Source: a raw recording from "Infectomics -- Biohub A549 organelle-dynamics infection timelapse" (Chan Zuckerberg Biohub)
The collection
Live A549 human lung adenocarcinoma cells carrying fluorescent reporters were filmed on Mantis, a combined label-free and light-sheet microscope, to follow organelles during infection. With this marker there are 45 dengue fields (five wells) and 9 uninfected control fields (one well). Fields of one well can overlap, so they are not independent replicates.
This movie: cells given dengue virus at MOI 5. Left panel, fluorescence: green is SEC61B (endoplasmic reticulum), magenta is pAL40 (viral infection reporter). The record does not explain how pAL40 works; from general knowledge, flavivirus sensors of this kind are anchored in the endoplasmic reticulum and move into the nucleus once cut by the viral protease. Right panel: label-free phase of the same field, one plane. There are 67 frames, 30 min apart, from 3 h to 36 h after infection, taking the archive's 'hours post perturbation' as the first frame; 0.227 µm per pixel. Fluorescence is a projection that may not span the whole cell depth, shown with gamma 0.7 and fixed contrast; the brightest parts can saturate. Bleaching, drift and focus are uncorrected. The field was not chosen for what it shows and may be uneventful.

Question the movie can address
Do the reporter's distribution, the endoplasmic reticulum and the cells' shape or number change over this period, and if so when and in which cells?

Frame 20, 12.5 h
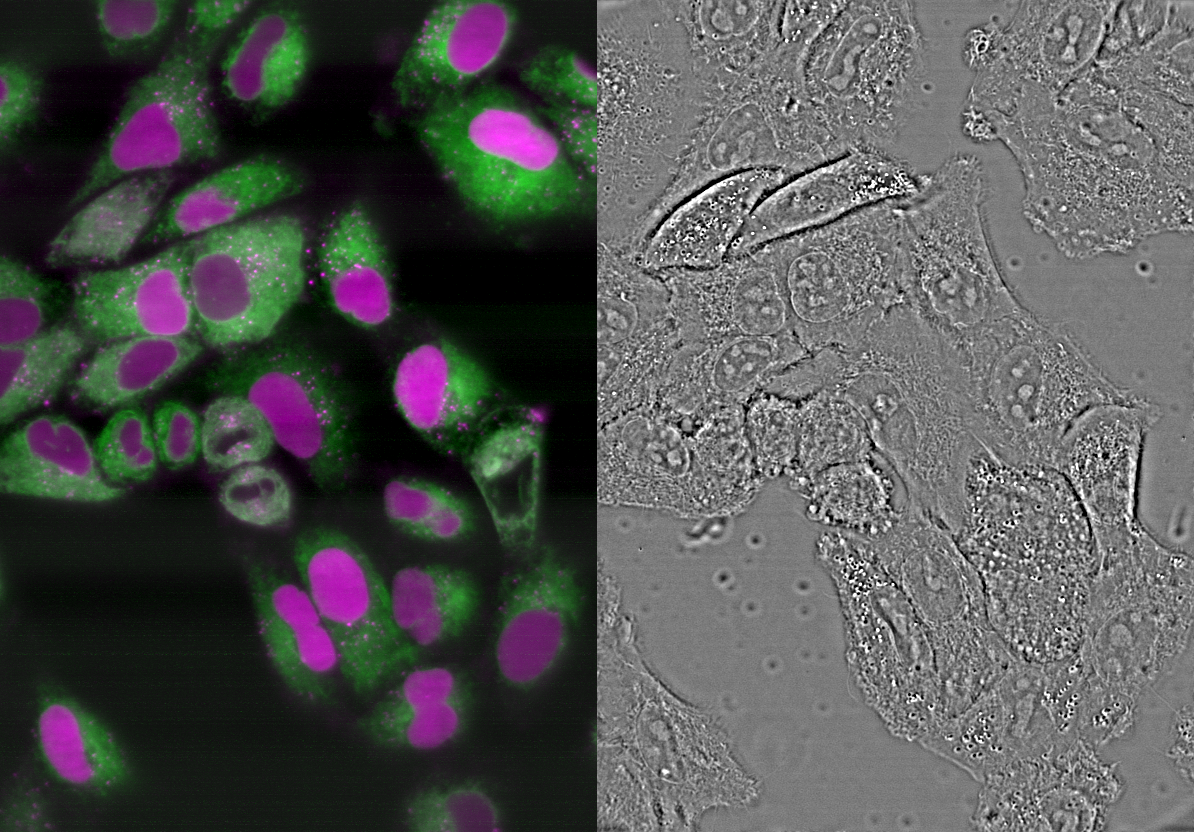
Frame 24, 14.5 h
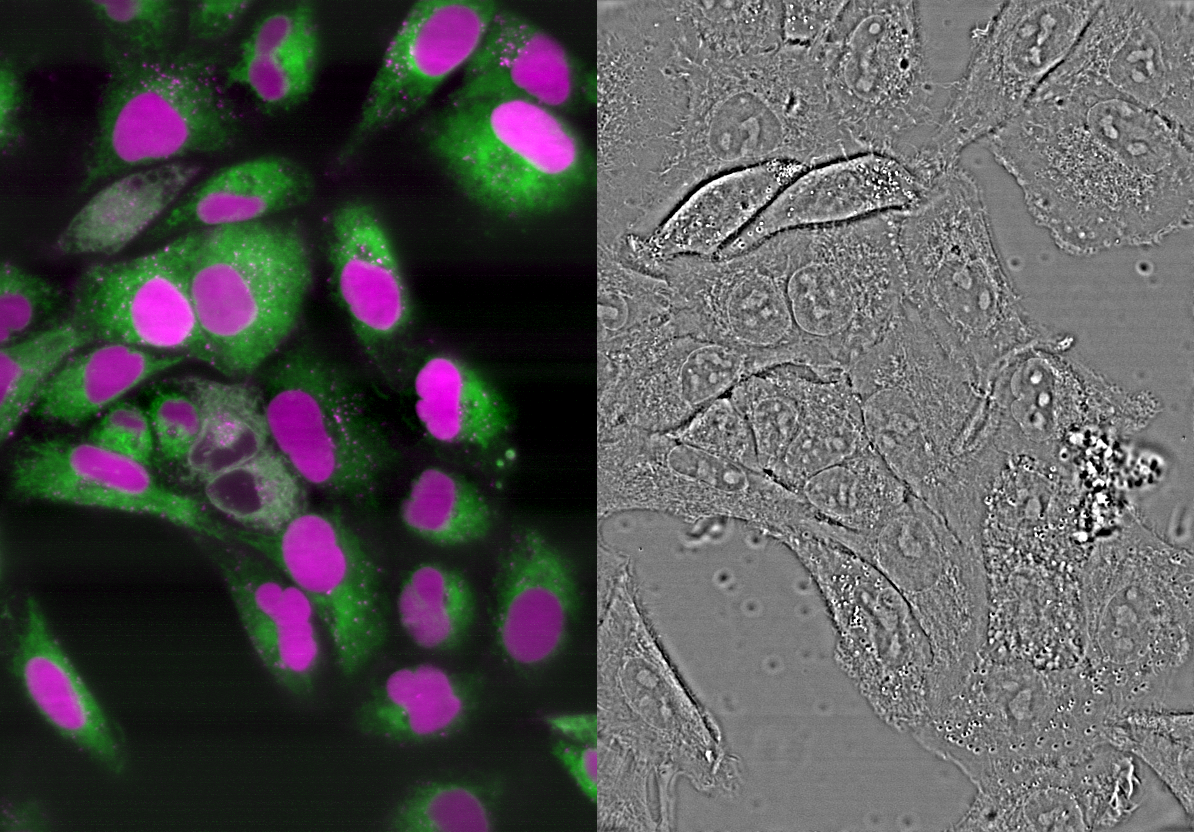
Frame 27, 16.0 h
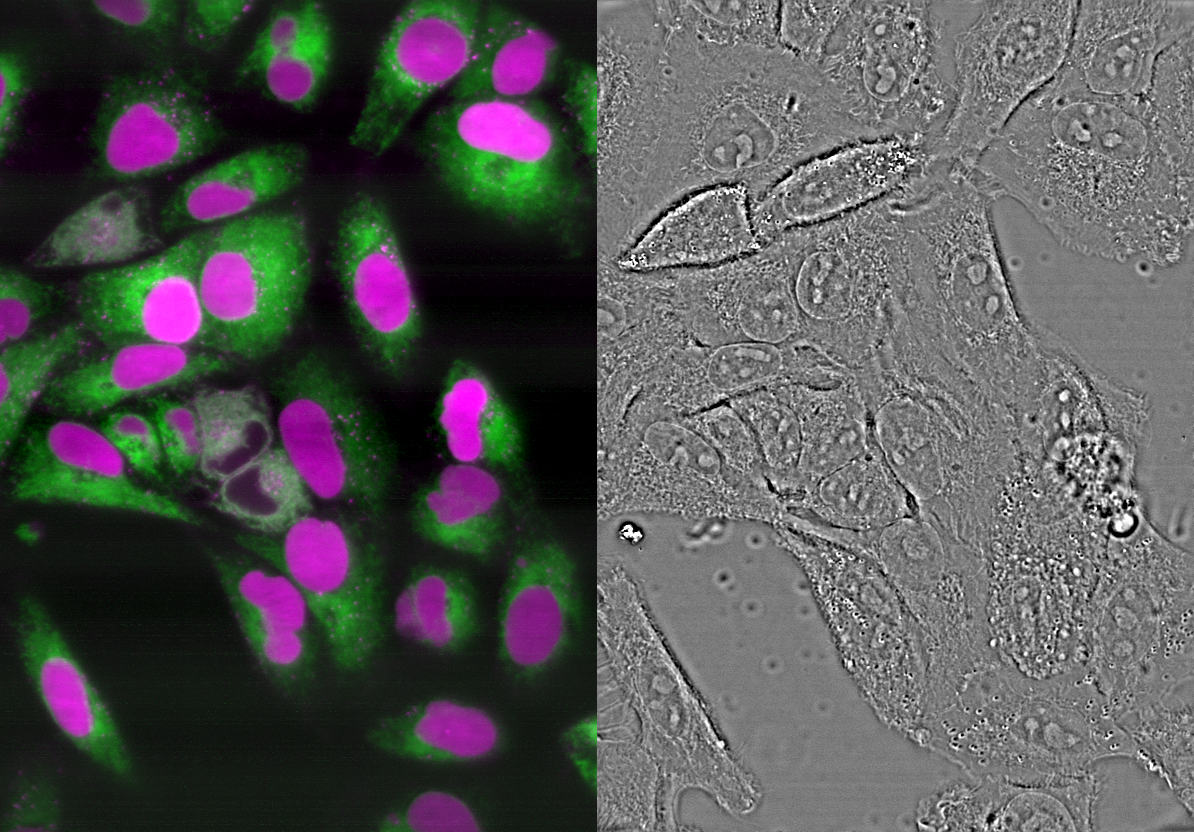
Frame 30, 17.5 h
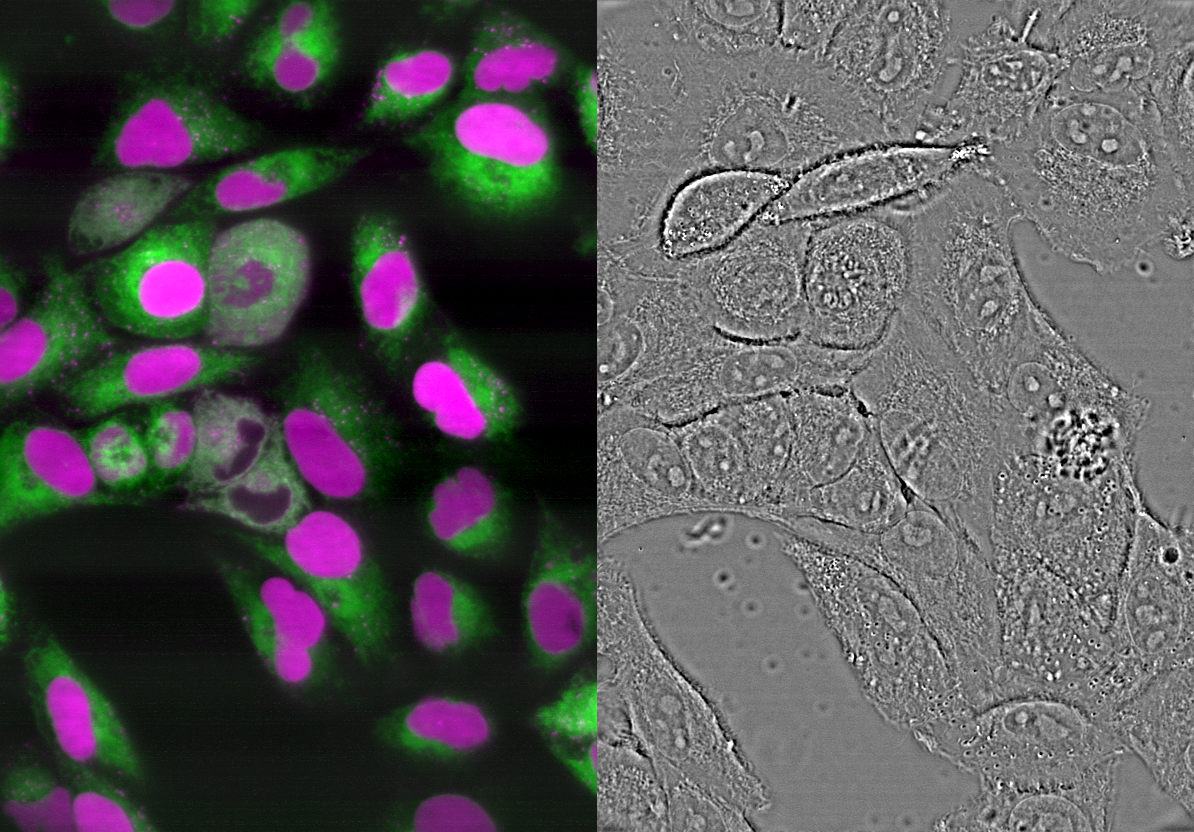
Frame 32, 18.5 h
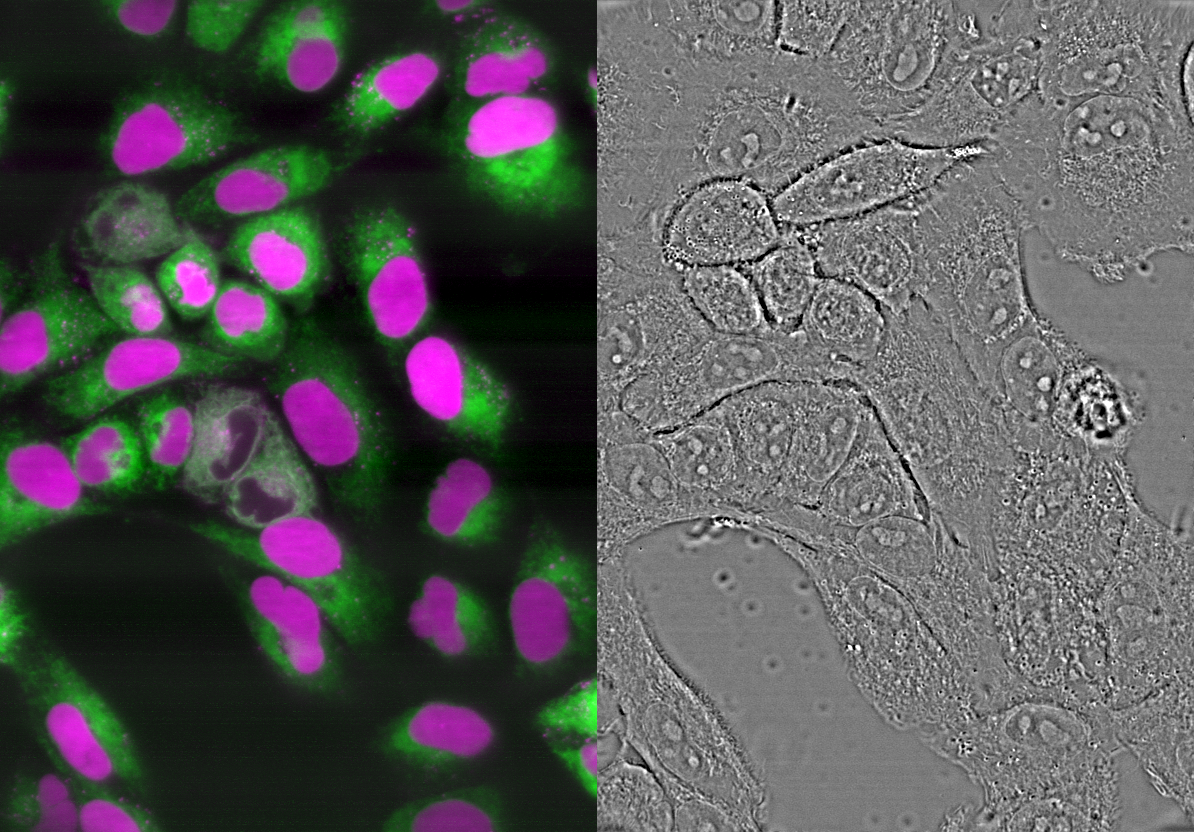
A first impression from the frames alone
Two lineages never release pAL40, even late, beside cells filled for most of the movie. Seen: these cells keep dark nuclei and ER-held pAL40 to 36 h. The upper-left cell passes through mitosis at 21.5-22 h and its daughters still do not fill. Known: dengue progeny can be released within about a day, so second-round infection of contacting neighbours would be possible before 36 h, but none shows. Inference: they may be uninfected and protected (for example by interferon from neighbours, since A549 cells are interferon-competent), infected with low protease, or carrying an uncleavable or saturating reporter. Holdouts that stay negative through the likely second-round window differ from cells that are merely late.

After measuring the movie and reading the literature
A few dividing cells keep the reporter uncut
In one film of lung cells given dengue virus, two small cell families (four cells at the end, beside 27 bright nuclei) never clearly showed the infection signal in 36 hours; the virus may simply have missed them, but the film cannot prove they were uninfected.

First, what could not be tested: whether these cells are infected. No viral or interferon stain exists, so the cause stays open, and one measurement runs against calling them plainly uninfected.

Seen: by 36 h, four cells in two lineages have unfilled nuclei beside 27 filled objects. A central cell divides at 12-12.5 h; both daughters stay dark and one rounds for mitosis at 35.5-36 h. An upper-left cell divides at 21.5-22 h into two more dark daughters. A fifth ER-only cell vanished unfilled at about 13-14 h.

Nuclear signal in the four is 0.024-0.134 against a filled median of 0.272. The ranges touch, so the contrast with surrounding ER is the better guide: filled nuclei exceed it about tenfold, dark nuclei at most equal it. Against a simple reading, at 36 h the nucleus/ER ratio of three of three measurable holdouts (0.61-0.81) exceeds the control maximum (0.55), and one upper-left daughter brightens slightly in both nucleus and ER. Haze from filled neighbours or faint cleavage could explain this; I did not separate them.

Could the display have made it? The projection may omit depth, and between about 10.5 and 20.5 h ER lies over the upper-left nucleus, which is unreadable then. Later nuclei are sharply outlined, so a projection artefact is unlikely. Gamma was undone, but saturation and black-point scaling limit the numbers.

A similar lineage is seen in one of four other infected fields (B3, by eye, at an edge). A4, A3 and B4 show none, and the one control opened shows no filled nuclei in sampled frames.

Adjacent look-alike cells filled in both lineages, which weakens a broken reporter if they are sisters, but that division was not filmed. Division itself says little, since filled cells divide too.

The first reader's second-round argument is weak. First fills run to about 20 h. The nearest paper opened, PMC4697809, reports particles from 16 h, about 20 h to reporter visibility, and mostly secondary positives at 36-72 h in A549 cells. With this faster sensor some second-round fills could begin near 24 h, but many would come later (inference). None of three lineages converted after 20 h, which is too few to show protection.

Chance escape is the simplest explanation: about three of roughly eighty founders (rough count, inference). Interferon protection, already described there, and low-protease infection remain possible. What is left as new is small: three unfilled lineages followed through division with a protease sensor. NS3 staining and filming to 72 h would decide.

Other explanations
(1) Interferon protection, as well as or instead of chance: about 30% that it contributes (overlaps the main explanation). For: 0 of 3 ER-held lineages converted after about 20 h in sampled frames; published A549 work. Against: n = 3 and the second-round window is mostly outside the film. Untested here.
(2) Infected with protease too low to fill the nucleus: about 15%. For: late ratios above control, and a small nuclear rise in one upper-left daughter. Against: no fill comparable to the slow converters; ER signal rose in that daughter too; haze not excluded.
(3) Uncleavable or defective reporter: about 10%. Against: in 2 of 2 lineages in this film the adjacent look-alike cell filled (by about 8.5-9 h and 10-11 h). Sisterhood was not filmed.
(4) Reporter too weak to see: unlikely for the upper-left founder (ER 0.158 at frame 8, partner 0.174; one cell). The central founder's early ER was judged by eye only.
(5) Projection or focus hiding a filled nucleus: unlikely from frame 44, where dark outlines are sharp. Cannot be excluded for the upper-left cell between about 10.5 and 20.5 h, though later darkness argues against a lasting fill.
(6) Mitosis dispersing an already released reporter: unlikely; filled cells that divided refilled within about an hour.

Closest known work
Nearest opened: PMC4697809 (passages), live imaging of dengue in interferon-competent A549 cells with viral and interferon-response reporters. Same: cell line, virus, 30-60 min tracking, infected cells beside virus-negative ones, and heterogeneous interferon protection of naive cells. Differs: reporter virus rather than a host-cell protease sensor, live spread films at low dose (0.1-0.2) over 72 h, interferon response measured. It places most secondary positives at 36-72 h, which weakens the first reader's second-round argument. Left as new: only that 3 reporter-bearing lineages are seen unfilled with a protease sensor at nominal MOI 5, followed through division; no mechanism.
PMC9682998 (abstract only): respiratory syncytial virus-induced interferon protects A549 bystanders from influenza A; different viruses.
PMC11614287 (abstract only): reporters with dengue cleavage sites in mosquito cells; not holdout tracking.

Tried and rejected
Reporter absent in holdouts: no, for the one founder measured against its partner.
Slow leakage: not fully rejected. No fill, but late nucleus/ER ratios exceed control, and one daughter's nucleus and ER both rise.
Holdouts equal to control: not supported late (3 of 3 above the control maximum at frame 67).
Continued division as a sign of non-infection: dropped, because filled cells also divide.
Late conversion in five infected fields: latest first fills seen about 14.5-19.5 h (B3) and 17.5-20.5 h (B4), none later among reporter-bearing cells in sampled frames.
Green-only dark nuclei in A4, B3 and B4 as holdouts: rejected for lack of magenta.
Not done: local-haze subtraction, measurement of the B3 lineage, the other three controls, full tracking of founders.

